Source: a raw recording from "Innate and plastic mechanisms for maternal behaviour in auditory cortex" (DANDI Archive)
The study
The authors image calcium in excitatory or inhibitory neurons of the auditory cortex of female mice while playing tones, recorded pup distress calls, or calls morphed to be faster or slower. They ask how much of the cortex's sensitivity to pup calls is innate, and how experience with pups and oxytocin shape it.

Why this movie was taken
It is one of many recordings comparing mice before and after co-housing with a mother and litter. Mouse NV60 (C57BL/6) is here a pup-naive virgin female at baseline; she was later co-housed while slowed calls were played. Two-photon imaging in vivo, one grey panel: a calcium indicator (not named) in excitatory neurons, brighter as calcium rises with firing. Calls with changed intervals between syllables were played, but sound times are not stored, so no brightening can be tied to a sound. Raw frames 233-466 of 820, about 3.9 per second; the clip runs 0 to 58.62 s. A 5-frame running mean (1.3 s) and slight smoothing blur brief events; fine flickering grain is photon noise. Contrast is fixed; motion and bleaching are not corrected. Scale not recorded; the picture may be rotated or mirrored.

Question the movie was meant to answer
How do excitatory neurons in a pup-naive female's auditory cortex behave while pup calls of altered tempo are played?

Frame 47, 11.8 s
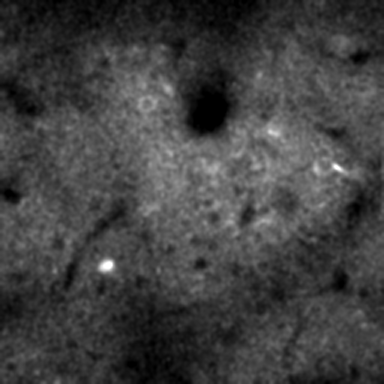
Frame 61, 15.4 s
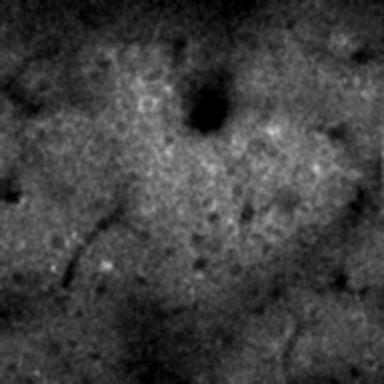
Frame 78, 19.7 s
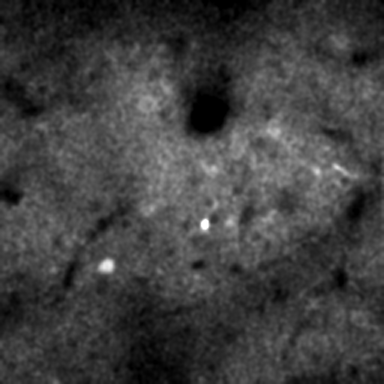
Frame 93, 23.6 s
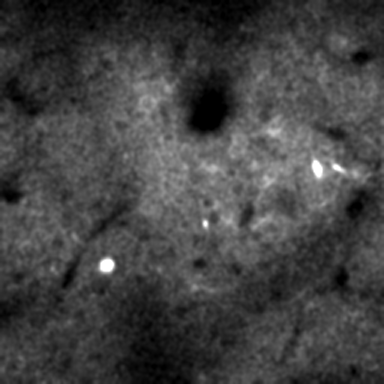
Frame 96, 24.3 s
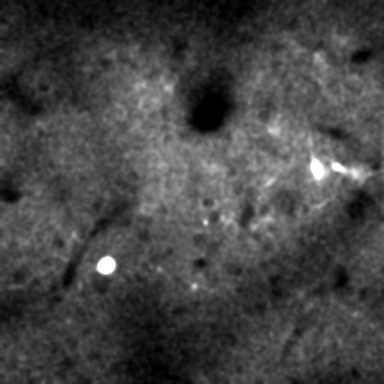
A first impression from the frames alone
Two distant structures on opposite sides of the field share intermittent calcium rises. Seen: the compact neuron and the narrower process brighten together near 11.8, 19.7, 23.6, 29.4 and, weakly, 37 s, while most somata between them stay quiet. The link fails at about 32 s, when only the compact neuron reloads, and at 57.9 s, when only the process lights up. The summary gives a correlation of 0.64 here and 0.62 in another baseline recording of the same field, above every time-shifted comparison tested. Inference: a sparse, intermittent common input (call, arousal or internal ensemble) is likelier than a fixed connection. The process could also be a long branch of a neuron whose soma lies outside the plane. A shared focus change is the main rival.

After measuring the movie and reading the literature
Distant cell and fibre often flash together
In a mouse's hearing cortex, one round cell and a thin fibre on the far side of the picture brightened together at several of their flashes but not all, which fits a shared input, although the recording cannot show what that input is.

Not tested, first: sound times, arousal and depth are not available, so what drives the shared flashes is unknown.

What is seen is real. A round cell at lower left and a thin process at the right edge, about 250 pixels apart, brighten together at 5 of 8 events inspected in the main movie, strongly at 3 (11.3, 19.4, 23.2 s). Three fail: the cell rises without a fresh process rise at 31.3 and 52 s, and the process alone at 57.4 s. The correlation is 0.62, and 0.65 in a second baseline recording, where 3 of 8 inspected times pair and the 49 s event is nearly cell-only.

Processing could have made a false link, so I tested it. Registration, removing displacement and global brightness, and using still frames leave it. Taking every fifth frame, so that running means do not overlap, leaves 0.62-0.66; dropping any one event leaves 0.50-0.67. Clipping at display white does not matter, because the mostly unsaturated rim agrees. The excerpt is 234 of 820 raw frames, and events outside it are unseen. A shallow depth shift cannot be measured, but event maps are local.

One of my measures is weaker than it looked. Beating all time shifts is passed by 11 of 11 far pairs with r of at least 0.6 in this field, so it does not correct for the pair being picked after looking. Repetition in the second recording is the better evidence, and it comes from one mouse.

The pair framing is narrow. In the 23, 32 and 41 s events, right-side dendrite-like pieces and neuropil brighten too; the smaller events (11.5, 19.6, 57.9 s) show little of this. A small group with changing membership is inferred. A branch of one neuron is disfavoured by the failures, not excluded.

I also withdraw a claim. I had called such pairs ordinary in all five movies. With distance over 150 pixels and at least 3 matched onsets, they occur in NV21 (2 of 393 active pairs) but not in NV115 (0 of 488). The post-co-housing movie of the same mouse shows no link, but its process is not securely identified.

The kind of result is known: heavy-tailed correlations among pyramidal cells of mouse auditory cortex, attributed to common input or interaction (PMC6737089). What remains new is this instance only. The source paper could not be opened; the record and abstract do not mention it. The first reader's preference for an intermittent common input is reasonable but its source is open. Interest is low.

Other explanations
1. Chance overlap of two sparse traces plus selection, about 14%. For: few events; pair chosen post hoc; shift test passed by all 11 of 11 high-r pairs. Against: the same pair recurs in a second recording and no single event carries the value.
2. Same neuron (branch of the compact cell), about 7%. For: zero lag, r up to 0.87 with the distal blob. Against: compact-only at 31.3 and 52 s, process-only at 57.4 s, no branch seen. Branch-specific events could explain failures; no depth stack to test it.
3. Focus change or motion, about 4%. Displacement under 1 px and regression leave r intact; event maps are local. Depth is unmeasured.
4. Direct synaptic link, about 3%. Not testable at 3.9 frames/s after a 1.3 s mean.
5. Bright-pixel spill or crosstalk, under 2%: different scan rows and independent events.

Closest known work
Nearest opened: PMC6737089 (passages): two-photon imaging of pyramidal cells in awake mouse A1; heavy-tailed pairwise correlations in ongoing and tone-evoked activity, read as common input and/or interaction over distance. Same: area, method, phenomenon. Differs: tones and GCaMP6s population statistics. Left as new: only this instance, a cell and a dendrite-like process in a pup-naive female during pup-call playback.
PMC8376248 (opened, passages): coactive groups in mouse V1 L2/3, over half stable across days, found with circular-shift surrogates. Same: recurring coactivity. Differs: visual cortex, many days.
PMC5519560 (abstract): neuropil noise correlations coherent across V1. PMC4697675 (abstract): a model citing discrete population states in auditory cortex. PMC6974354 (abstract): soma-trunk-tuft coupling in V1 L5, relevant to the same-neuron rival.

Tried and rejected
Motion, global brightness and saturation as causes: tested, did not remove the link. The 5-frame running mean and a single dominating event: tested, did not remove it.
My own earlier claim that such pairs are ordinary in all five movies: withdrawn. The 1.0-4.6% figure over 60 px includes weak spots and perhaps pieces of one neuron, and the four-of-four matched NV21 pairs include regions lined up near one cell. With distance over 150 px and at least 3 matches it holds in NV21 (2 of 393) and not in NV115 (0 of 488) or rec_15981152 (0 of 14).
Stimulus locking by moduli or a period scan: nothing, 5-6 events, low power. Leader/follower order: zero-lag peak, asymmetry of opposite sign in the two movies. Mapping into rec_15981152: uncertain.

